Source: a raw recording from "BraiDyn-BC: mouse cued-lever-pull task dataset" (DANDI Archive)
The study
Wide-field calcium imaging of mouse dorsal cortex over 15 sessions in which water-restricted, head-fixed mice learn to pull a lever with the right forelimb within 1 s of a tone and hold it for a water drop. Rest and anaesthetised sensory sessions were also recorded.

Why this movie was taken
One of many routine recordings, not chosen for its content; it may be uneventful. Awake male VGluT1-Cre::Ai162 mouse (VG1-GC#85, 115 days), training day 8. GCaMP6s in excitatory neurons reports population calcium activity, imaged through intact skull. Olfactory bulbs top, visual cortex bottom, left hemisphere left. Left panel: blue-excited fluorescence, fixed contrast. Right panel: blue minus violet dF/F against each pixel's 25th percentile in the clip, -6.4% (black) to +24.5% (white); some vessel signal may remain. Clip 0-59.4 s, 199 frames, about 0.3 s each (9 raw frames averaged), so faster events are blurred. Tones with successful pulls: 3.9, 25.0, 47.1 s; water: 4.3, 25.8, 47.3 s. Main other pulls: 10.4-11.8, 16.4-17.4, 30.1-31.6, 34.6-36.2, 39.2-39.8, 42.9-43.7, 54.7-55.9 s; licks accompany many pulls. Spatial scale not recorded.

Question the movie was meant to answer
How does activity across the dorsal cortex relate in time and place to tones, lever pulls, licking, reward and body movement?

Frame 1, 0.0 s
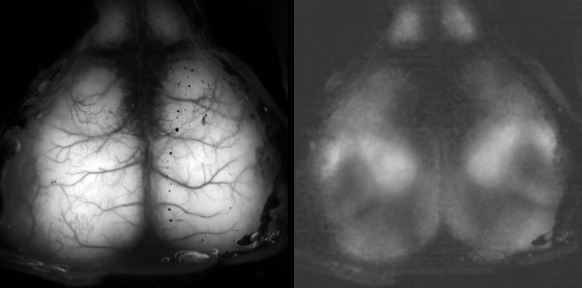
The dorsal cortex of this awake mouse is already active about 4 s before the first tone. VGluT1-expressing excitatory neurons carry GCaMP6s, which brightens when calcium enters during spiking and fades over roughly a second, so each patch reports pooled, slightly lagging activity from many cell bodies and their neuropil. Under blue light the tissue mostly shows resting indicator fluorescence, crossed by light-absorbing vessels.

In the corrected signal, both hemispheres show raised activity in a medial parietal patch that runs forward and outward, probably the hindlimb, trunk and forelimb somatosensory maps, and in a lateral strip that probably includes face cortex. The dimmer territory between them probably contains much of the whisker barrel field. Medial frontal cortex is comparatively quiet and visual cortex only moderately raised, while both olfactory bulbs are raised, perhaps with sniffing.

No listed pull is under way, and the load sensor averages only 0.3 of its session mean over the opening 2 s. The pattern therefore fits the tail of an earlier posture shift or other body movement better than a strong new one. Its near symmetry does not rule out use of one limb: in mice handling food, average motor cortical firing is similar for the opposite and the same-side paw (PMC13104950). One frame cannot show when it began. The experiment asks how tone, pull, lick and water recruit auditory, motor and somatosensory circuits, and how far general movement accounts for that activity.

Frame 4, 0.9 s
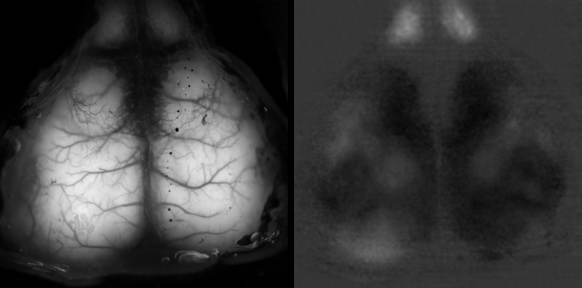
The bout of sensorimotor activity is ending. With no listed pull, tone or water drop in this interval, and a load sensor that is low, excitatory neurons in the limb/trunk and lateral face territories reduce their firing together in both hemispheres, and their GCaMP6s signal fades nearly to baseline by 0.9 s, with most of the loss after 0.3 s. Part of this slope is calcium clearance and slow indicator unbinding, so spiking probably fell earlier. Medial frontal cortex and the probable barrel field sink below their own 25th-percentile level, which fits a brief cortex-wide lull in shared excitatory drive. Blue fluorescence falls before any blood correction, so the correction did not create the fall.

Left posterior visual cortex follows a different course: it brightens to a peak near 0.6 s while its right counterpart only fades, then declines more slowly than its surroundings. This one-sided rise could be spontaneous or visually driven; the movie cannot tell. The olfactory bulbs stay raised throughout, so their signal is not tied to the cortical decline.

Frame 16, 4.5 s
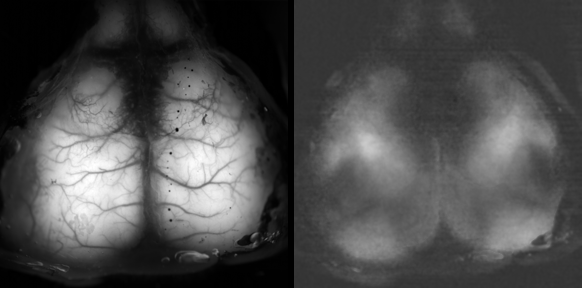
The cortex switches from shared quiet to a task-linked sensorimotor response. The lull first deepens, with both hemispheres well below baseline at 1.5 s; medial frontal and hindlimb/trunk cortex recover by about 2.1 s, forelimb, face and visual cortex later. Blue fluorescence itself falls about 5% while the violet-derived blood estimate barely changes, so synchronised withdrawal of excitatory drive explains this dip better than residual blood signal. The olfactory bulbs fade later, dipping below baseline around 2.7-3.3 s.

Before the tone, activity moves between networks: medial frontal, midline posterior (probably retrosplenial) and left probable barrel cortex rise at 2.7 s while limb cortex stays low, and visual cortex joins by 3.0-3.3 s. At 3.6 s medial frontal cortex and both probable barrel fields fire as a compact paired burst, strongest in the left barrel field. It precedes the tone, so whisking or spontaneous activity is likelier than a cue response.

Limb cortex stays flat at 3.9 s, as the tone sounds. Forelimb and lateral frontal cortex, with visual cortex, brighten in the frame at 4.2 s, which contains the pull onset and water at 4.3 s, and strengthen by 4.5 s. The compact peak in left forelimb cortex fits right-limb command and touch feedback; the bilateral spread suggests posture, licking or arousal. GCaMP6s lag and the frame averaging prevent separating a delayed tone response from pull and reward.

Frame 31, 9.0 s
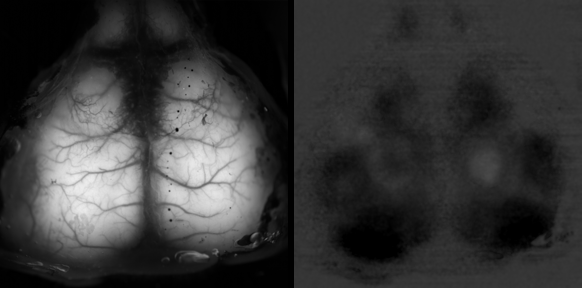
The cortex keeps processing movement while the mouse works the lever, then falls into a second lull. The lever is held from 4.3 to 6.4 s and moved again from 6.8 to 7.5 s, lick contacts run from 4.4 to 6.1 s, and the load sensor reads 1.5-1.8 times its session mean. Sustained limb firing therefore has an obvious movement correlate and need not reflect reward. The left forelimb map is overtaken by the right from about 5 s, which peaks near 6.0 s at about 24% dF/F, although the trained paw is the right one; both hindlimb/trunk maps strengthen too. Bilateral firing fits other work, in which average motor cortical firing was similar for either paw (PMC13104950); the right excess may come from bracing or stepping with the left limb. The probable barrel fields stay darker beside active limb cortex, so the drive is not uniform. The olfactory bulbs rise modestly.

Lateral frontal-face cortex peaks only at 7.5-7.8 s, well after the last lick contact, so licking alone does not explain it. Between 7.5 and 8.4 s the pattern collapses: visual cortex is already below baseline while limb and face cortex still glow. By 9.0 s only a right hindlimb/trunk patch clearly remains. The lull arrives about 1.5 s after the last lever movement, with the load sensor down to 0.3, which fits the end of movement or arousal.

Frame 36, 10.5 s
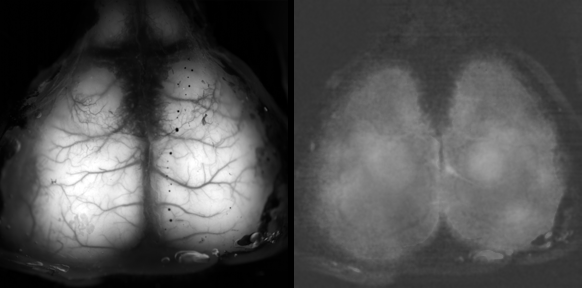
The cortex leaves the lull region by region, then activates broadly around the pull at 10.4 s. Medial frontal neurons, probably in secondary motor cortex, lead: they rise in both hemispheres from 9.3 s and stand out near 9.9 s, while visual cortex is still mostly suppressed. The rise may reflect preparation for this uncued pull, though unlisted body movement could also drive it. In other mice, wide-field signals predict self-initiated lever pulls seconds ahead, but the information is spread across the cortex and is richest in limb cortex (PMC9671502), so a medial frontal lead is not a proven signature of preparation.

The probable barrel fields, silent at 9.0 s, brighten on the left by 9.6 s and on both sides by 9.9 s, perhaps with whisking. Limb cortex recovers alongside them, and its right hindlimb/trunk patch stays prominent.

Around pull onset, almost all dorsal cortex brightens within 0.3 s, without a clear left forelimb peak, and medial frontal cortex rises further with it. Widespread movement or arousal drive could explain this, but the sudden vessel outlines suggest that uncorrected blood signal adds to the rise; the brain shows no measurable sideways shift.

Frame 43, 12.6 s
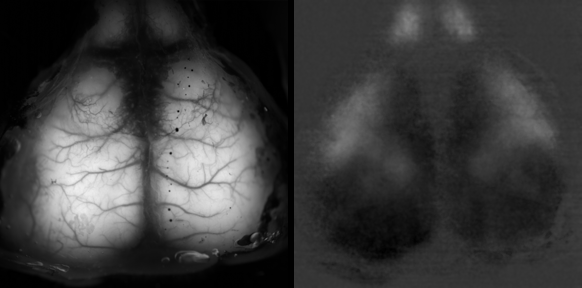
The broad activation sharpens into a bilateral body-movement pattern during the uncued pull, then shrinks to face cortex. Limb sensorimotor neurons brighten by 10.8 s and stay strong through 11.4 s, more on the right, although a right-forelimb command might be expected to favour the left. The same right excess appeared while the lever was held after the first tone, so it may belong to sustained pulling, with left-limb bracing as one possible source. Vessel outlines fade by 11.4 s while these maps persist, so calcium activity explains them better than the initial cortex-wide jump.

Medial frontal cortex falls as the pull continues, which fits a role near initiation but does not prove it. The left probable barrel field darkens steadily, whereas the right dims and then partly recovers by 11.7 s. Visual cortex, especially on the right, peaks around 11.1-11.4 s.

After the pull ends at 11.8 s, limb signal drops quickly and visual cortex sinks below baseline, left first. The lateral frontal-face strip peaks near 12.0 s and outlasts both. Lick contacts stopped at 11.5 s, so non-contact mouth movement, paw return or indicator decay must carry the rest. The olfactory bulbs rise late, peaking near 12.0-12.3 s, perhaps with sniffing, and again follow their own time course.

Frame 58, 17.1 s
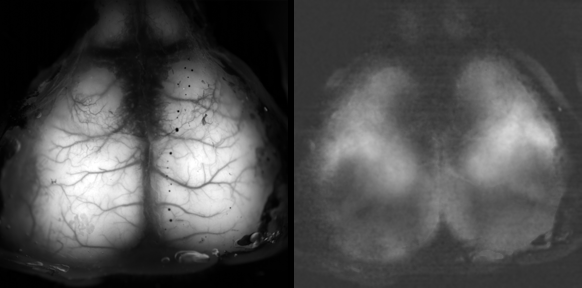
The cortex breaks into small paired networks, quiets, then re-engages for the uncued pull at 16.4 s. By 13.2 s the lateral strip has given way to one frontal and one lateral focus in each hemisphere, while limb cortex is suppressed. Linked whisker sensory and motor areas probably fire together here, perhaps with whisking; no lick contact is recorded between 11.5 and 17.0 s. By 14.1 s frontal-face cortex falls well below baseline as midline posterior and visual cortex recover. Visual cortex is brightest at 14.4 s, before any listed event, so this may be spontaneous. A brief lever pull at 14.8 s is followed only by a weak, diffuse rise at 15.0 s, so a small pull does not require a large limb response.

Almost all dorsal cortex is low at 15.6-16.2 s, just before the next pull. Medial frontal cortex is only less suppressed, so the clear early rise seen before the 10.4 s pull is not repeated here, weakening the preparation reading.

By 17.1 s limb, face and lateral frontal neurons are strongly active bilaterally, again more on the right, while medial frontal cortex stays low. The load sensor is high (1.7), so a whole-body contribution is likely. Vessel outlines at 16.8 s point to some residual blood signal, without a measurable sideways brain shift.

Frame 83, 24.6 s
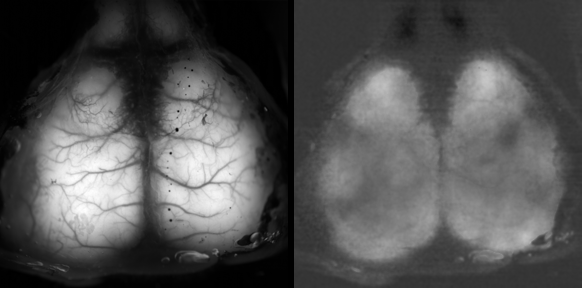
Limb cortex stays active in two waves for about 5 s after the pull ends at 17.4 s, because the mouse keeps moving. The first wave peaks near 18.0-18.3 s, around a brief lever movement at 18.2 s, and falls to less than half by 20.1 s. The second accompanies lever movements at 20.5, 21.0 and 21.5 s, with the load sensor at 2.1 times its session mean, and is strongest in both hindlimb/trunk maps at 21.6-21.9 s, about 24% dF/F on the left. The shift from face and lateral frontal cortex into hindlimb/trunk maps suggests that the rear body joins these later movements. The probable barrel fields remain darker. Visual cortex peaks later, at 22.2-22.5 s, more on the right, and is still bright at 22.8 s as limb signal fades, perhaps through arousal. The olfactory bulbs also peak at 22.2-22.5 s.

By 23.4 s limb activity has collapsed, sparing anterolateral frontal and some visual cortex. By 24.6 s cortex recovers broadly, strongest frontally, while the bulbs stay suppressed. This precedes the tone, so it is no cue response. Frontal rises also followed the lulls at 1.5 and 9.0 s, so they may mark renewed arousal as readily as pull preparation.

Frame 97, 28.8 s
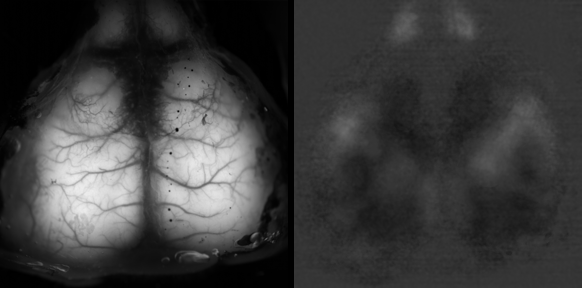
The cortex repeats the rewarded sequence: broad activation around the tone, focused sensorimotor drive during a long pull, then a lull. At 25.2 s, just after the 25.0 s tone, the frontally weighted pre-tone state is still present, but forelimb and lateral frontal signals have risen from 24.9 s. Lick contacts begin at 25.3 s and the lever moves at 25.7 s, so this early step could be a tone response, anticipatory licking or movement onset. Limb and face maps brighten strongly on both sides by 25.5 s, at about pull onset, before the 25.8 s water could matter much, and medial frontal cortex falls through 26.1 s.

The lever stays pulled until 27.7 s and licks continue to 27.3 s. The lateral and frontal parts fade first, leaving hindlimb/trunk maps on both sides and a right-sided extension into forelimb cortex through 28.2 s. As after the first reward, this right bias appears while the right paw holds the lever, perhaps with left-limb bracing. The left probable barrel field stays dark, while the right is slightly raised at 27.6-27.9 s.

The olfactory bulbs recover only by 26.7 s, after the cortical surge, perhaps with sniffing. Between 28.2 and 28.8 s limb activity collapses while the bulbs remain raised. Release about 1 s earlier explains this timing better than a fixed interval after water.

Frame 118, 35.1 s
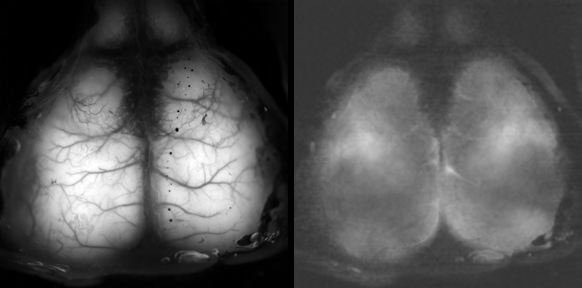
The cortex finishes its lull and runs through two pull cycles, each moving from a midline network to limb cortex. Suppression spreads through limb, frontal and visual cortex at 29.1-29.4 s. At 30.0 s, around the onset of the 30.1 s pull, medial frontal and probable retrosplenial neurons rise together. By 30.9 s limb and face maps dominate while medial frontal activity falls. Hindlimb/trunk cortex is strong on both sides at 31.8 s, just after the pull ends, and the load sensor averages 1.4 times its session mean, so the movement probably involves more than the trained paw. The probable barrel fields stay darker than this active surround.

By 33.0 s cortex has fallen below baseline, but the olfactory bulbs, brightest at 32.1 s, remain raised. The midline pair then returns with visual cortex by 33.9-34.2 s, before the 34.6 s pull, while limb and lateral frontal cortex remain suppressed. This restores some support for preparation, although recovery from a lull could produce the same order.

By 35.1 s forelimb and lateral frontal cortex lead a broad bilateral rise, without the earlier hindlimb/trunk emphasis. Sharp vessel outlines, without a measurable sideways brain shift, suggest that residual blood signal adds to it.

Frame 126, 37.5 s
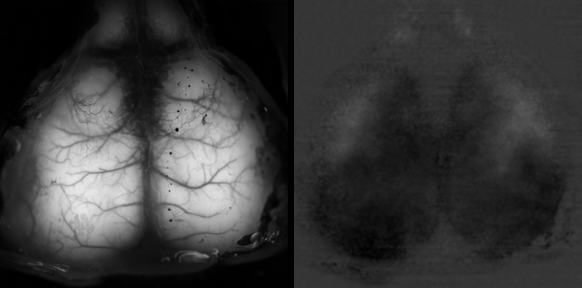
The cortex turns the broad pull-related rise into a whole-body movement pattern, then drops into another lull. Vessel outlines fade by 36.0 s while the limb maps persist, so residual vessel signal does not explain those maps. Left forelimb cortex is still strong at 35.4 s, fitting the right-limb pull, but by 36.0 s the peak lies in right forelimb cortex and extends into hindlimb/trunk. A similar left-to-right shift occurred while the lever was held around the first water drop; its return without reward ties it to sustained pulling, perhaps with bracing by the left limbs, rather than to reward.

Medial frontal cortex falls during the pull. After the pull ends at 36.2 s, lateral frontal-face cortex strengthens on both sides to 36.6 s around darker probable barrel fields. Lick contacts had stopped at 35.7 s, so licking does not readily explain this; paw return or jaw movement is possible, since a lateral motor area in mice serves both mouth and forelimb (PMC13104950). The olfactory bulbs peak near 36.3 s, possibly with sniffing.

Most limb signal then disappears by 37.2 s, leaving lateral frontal-face strips that fade by 37.5 s. The forelimb decline is smooth, and blue fluorescence alone falls in the same way, so an abrupt end of excitatory drive followed by indicator decay is sufficient.

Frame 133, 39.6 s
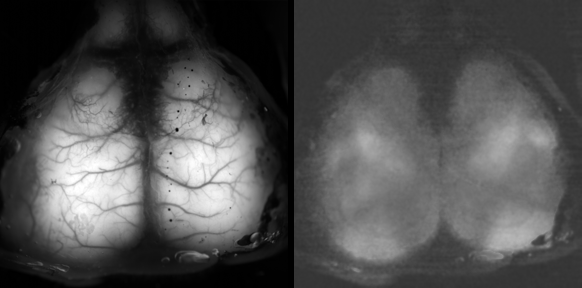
The cortex leaves its lull through a paired frontal-lateral network, then recruits limb cortex with the 39.2 s pull. Suppression continues to 38.1 s, with visual cortex deepest on both sides, while medial frontal neurons barely begin to recover. By 38.4 s they are bright on both sides, together with lateral patches in the probable barrel fields, the right one much stronger. Whisker sensory and motor areas are strongly connected in rodents, so this pairing, like those at 3.6 and 13.2 s, probably reflects whisking or whisker touch. It means the medial frontal rise need not be pull preparation, although it again precedes an uncued pull.

By 39.0 s the lateral patches have faded and probable retrosplenial and visual cortex join the persisting medial frontal activity, while limb cortex stays suppressed. Almost all cortex rises by 39.3 s; by 39.6 s forelimb maps peak on both sides, broader on the right, and medial frontal cortex no longer stands out. The bilateral pattern again suggests more than a one-sided command. The olfactory bulbs are still near baseline at this point, so they have not risen with the cortical bout.

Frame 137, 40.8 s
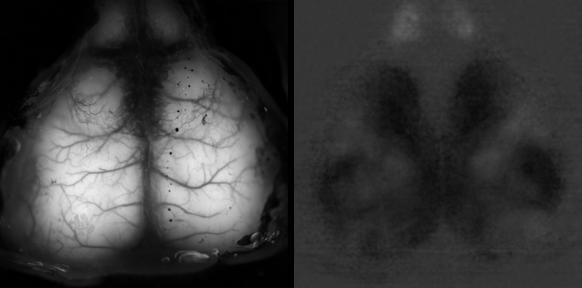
The cortex narrows the pull response to body and face maps, then falls into another lull about 1 s after the pull ends at 39.8 s. Limb neurons peak on both sides at 39.9 s; activity then concentrates toward the hindlimb/trunk maps by 40.2 s, which fits postural adjustment or sensory feedback as the forelimb relaxes. Medial frontal cortex drops out first, again inconsistent with sustained drive throughout the movement. Visual cortex lasts longer on the right.

By 40.8 s only faint limb activity remains, while medial frontal cortex and the probable barrel fields lie well below baseline. This bout ends sooner than those around the first two water drops because the lever movement itself was short, 0.6 s against 2-3 s, and lick contacts lasted only 0.3 s. The delay from release to lull is similar, so missing reward need not be invoked. The steep fall may include residual blood signal.

The olfactory bulbs begin rising at 39.9 s and stay moderately bright through the cortical collapse, perhaps with sniffing, so they join this bout late.

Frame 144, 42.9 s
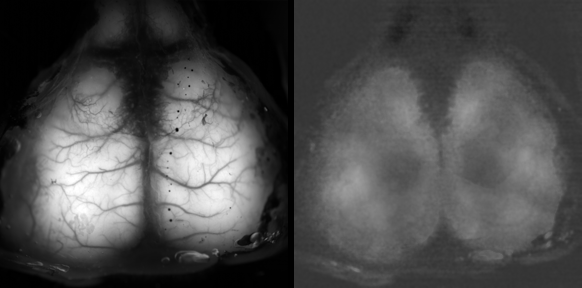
The cortex passes through its lull and rebuilds activity from whisker and frontal networks, reaching the 42.9 s pull with limb cortex lagging. Suppression is nearly cortex-wide at 41.1 s, while the olfactory bulbs still glow; they fade by 41.4 s and then sink below baseline as cortex recovers, again on their own time course.

At 41.4 s one patch in the right probable barrel field lights up within suppressed cortex, and it is gone by 41.7-42.0 s. Such local, one-sided firing fits a left whisker touch or a spontaneous event better than shared arousal or blood signal. Midline frontal and probable retrosplenial neurons recover by 42.0 s, then frontal and lateral areas strengthen on both sides through 42.6 s around dark hindlimb/trunk maps.

By 42.9 s almost all cortex is raised, strongest in medial frontal and probable barrel cortex. This pairing, seen also at 38.4 s, suggests whisking accompanies or precedes uncued pulls, so pull preparation remains inseparable from it. The brain shows no measurable sideways shift at this step, so motion is an unlikely source of the rise.

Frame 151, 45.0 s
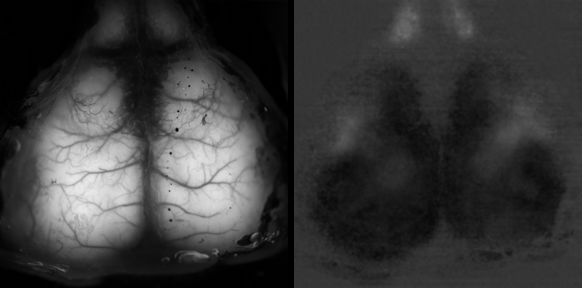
The cortex hands activity from the whisker-frontal network to limb, face and visual areas during the 42.9 s pull, then enters another lull. At 43.2 s nearly all dorsal cortex is raised, with bright vessel outlines that suggest residual blood signal. As these fade, limb and face maps peak on both sides by 43.8 s, while medial frontal cortex and the probable barrel fields dim. Visual cortex brightens strongly, right first. With no tone or listed visual stimulus, arousal or movement-related input is likely, though sight of the moving limb could contribute.

After the pull ends at 43.7 s, visual and limb signals fall, and lateral frontal-face cortex lasts longest, although lick contacts also stopped at 43.7 s. By 45.0 s most cortex is below baseline, about 1.3 s after release. This short bout resembles the previous one, and both followed pulls of under 1 s, whereas the 5 s of activity after the 16.4 s pull came with further lever movements up to 21.5 s. Bout length therefore follows continued movement rather than reward. The olfactory bulbs again rise late, from 43.5 s, and outlast cortex, perhaps with sniffing.

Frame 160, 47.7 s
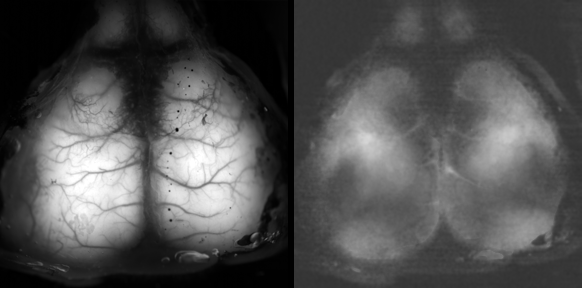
The cortex fires a brief whisker-frontal burst, falls quiet, then produces the third rewarded response. At 46.2 s medial frontal and probable barrel cortex brighten on both sides, with weaker probable retrosplenial signal, while hindlimb/trunk maps stay dark and forelimb maps rise only slightly. The burst is gone by 46.8 s, before the 47.1 s tone and with no pull under way. The lever moves at 47.2 s, only 0.1 s after the tone, which is early for a tone-driven response, so the mouse may already have been about to pull. The burst is therefore compatible with whisking, a spontaneous network event or an early, abandoned preparation. Uncorrected blue fluorescence fades just as fast, so the correction did not create the fall.

By 47.4 s forelimb maps are already rising on both sides, too soon after the 47.3 s water for drinking to be the main cause, and before the first lick contact at 47.7 s; tone, pull and touch are likelier. At 47.7 s they are strong, with a compact left peak fitting right-limb use, alongside face and visual cortex. Medial frontal cortex stays comparatively weak. Vessel outlines suggest that residual blood signal adds to the rise, since no sideways brain shift is measurable. The olfactory bulbs start rising with cortex this time, not late.

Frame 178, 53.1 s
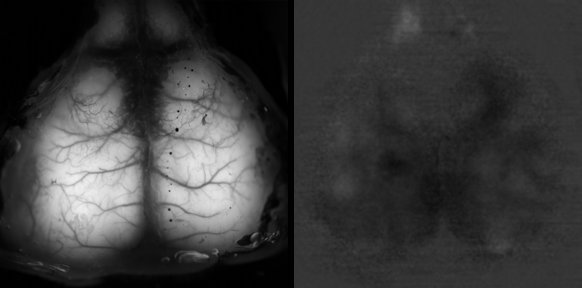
The third reward is followed by the longest post-water bout so far: limb cortex stays active until about 52.5 s, some 5 s after water, because the mouse keeps working the lever. The lever is pulled from 47.6 to 50.0 s, again from 50.5 to 51.1 s and at 51.4 s, and the load sensor reads 1.7-2.0 times its session mean. The forelimb-led response moves into both hindlimb/trunk maps by 48.6 s, again extending into right forelimb cortex. Hindlimb/trunk signal then builds without a break to a peak at 50.1-50.4 s, while forelimb and lateral frontal-face cortex ease to about 49.2 s and rise again, the face strip peaking at 51.0-51.6 s, well after the last lick contact at 49.3 s. This renewed frontal-face activity therefore accompanies lever and body movement rather than recorded licking.

The probable barrel fields stay darker than this surround, perhaps through local inhibition or little whisker input. By 53.1 s, about 1.7 s after the last lever movement, the bout has collapsed: the former left hindlimb/trunk peak is among the deepest dips, and blue fluorescence falls there too, while left probable barrel cortex is near baseline.

The olfactory bulbs build through the bout, perhaps with sniffing; the left bulb outlasts cortex and the right bulb.

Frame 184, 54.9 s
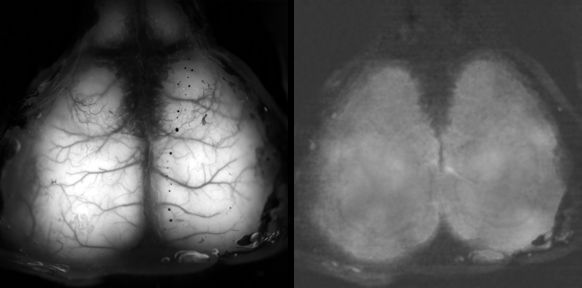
The cortex leaves its lull through the whisker-frontal network and reaches the 54.7 s uncued pull as a broad activation. At 53.4 s the probable barrel fields are still just below baseline; by 53.7 s medial frontal and visual neurons are rising clearly, about 1 s before the pull. Strong lateral patches, probably in barrel cortex, join at 54.0 s and persist through 54.3 s around darker limb maps. Frontal activity therefore slightly precedes the main lateral rise, so whisker input need not start it. Yet the similar burst at 46.2 s died away before its tone and pull, so whisking, arousal and preparation remain possible.

Visual cortex divides by side: the right peaks at 54.0 s while the left dips below baseline by 54.3 s, unlike a uniform arousal signal. By 54.6 s the right lateral patch fades as frontal, probable retrosplenial and limb activity builds. At 54.9 s nearly all cortex is raised, with weak limb peaks on both sides; a sharp midline vessel outline, without a measurable sideways brain shift, suggests some residual blood signal. The olfactory bulbs fade throughout, opposite to cortex.

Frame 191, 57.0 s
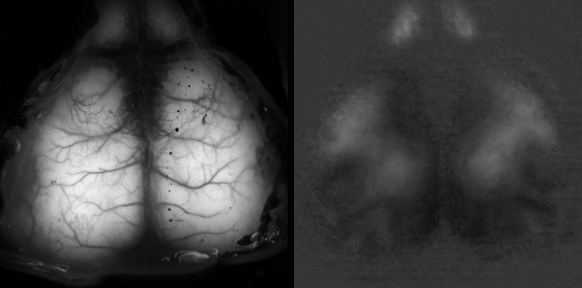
The cortex narrows the pull-related activation to limb, face and visual areas, then shuts down about 1 s after the pull ends at 55.9 s. Medial frontal neurons lose signal from 55.2 s, early in the pull, while limb and lateral face maps strengthen on both sides. These maps persist through 56.4 s after the midline vessel outline fades, so motion does not explain them. The left hindlimb/trunk map forms a compact peak, whereas activity on the right extends into forelimb cortex, again fitting bracing or left-limb movement beyond the right-limb command.

Visual cortex brightens first on the right, then on both sides by 55.8 s, and falls before the limb maps, as in the 42.9 s pull. By 57.0 s only faint limb and frontal-face activity remains around suppressed probable barrel and medial cortex; residual blood signal may deepen this dip.

The olfactory bulbs rise by 55.5 s, after cortex, and are still bright as it collapses, probably with sniffing.

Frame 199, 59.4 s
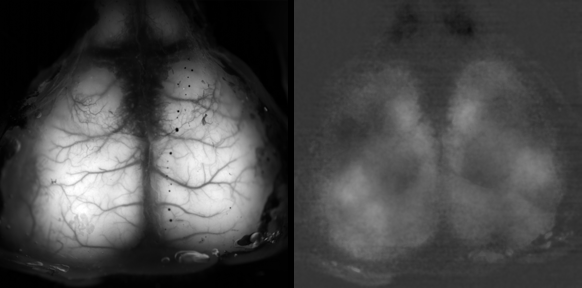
The cortex passes through another lull, then rebuilds through frontal, visual and whisker networks while limb cortex stays quiet. Suppression is deepest at 57.6 s in the probable barrel fields and visual cortex. By 57.9 s a frontal-to-lateral arc recovers in both hemispheres. Visual cortex lights up on both sides at 58.2 s, then falls below baseline laterally by 59.1 s. With no listed event and a load sensor at only 0.2 of its session mean, this is probably spontaneous or linked to arousal without much body movement, although unrecorded visual input is possible.

Limb maps sink further through 58.5-58.8 s, so recovery is not uniform. By 59.1 s medial frontal and probable barrel neurons fire together, with midline posterior (probably retrosplenial) cortex; the left barrel patch is compact. At 59.4 s activity spreads back into visual cortex, left more strongly, around dim hindlimb/trunk maps.

The same network came before several uncued pulls, but at 46.2 s it died away before the tone and pull that followed about 1 s later. The clip ends here, so whether a pull follows is unknown. The olfactory bulbs fade below baseline as cortex recovers, again on a separate time course.

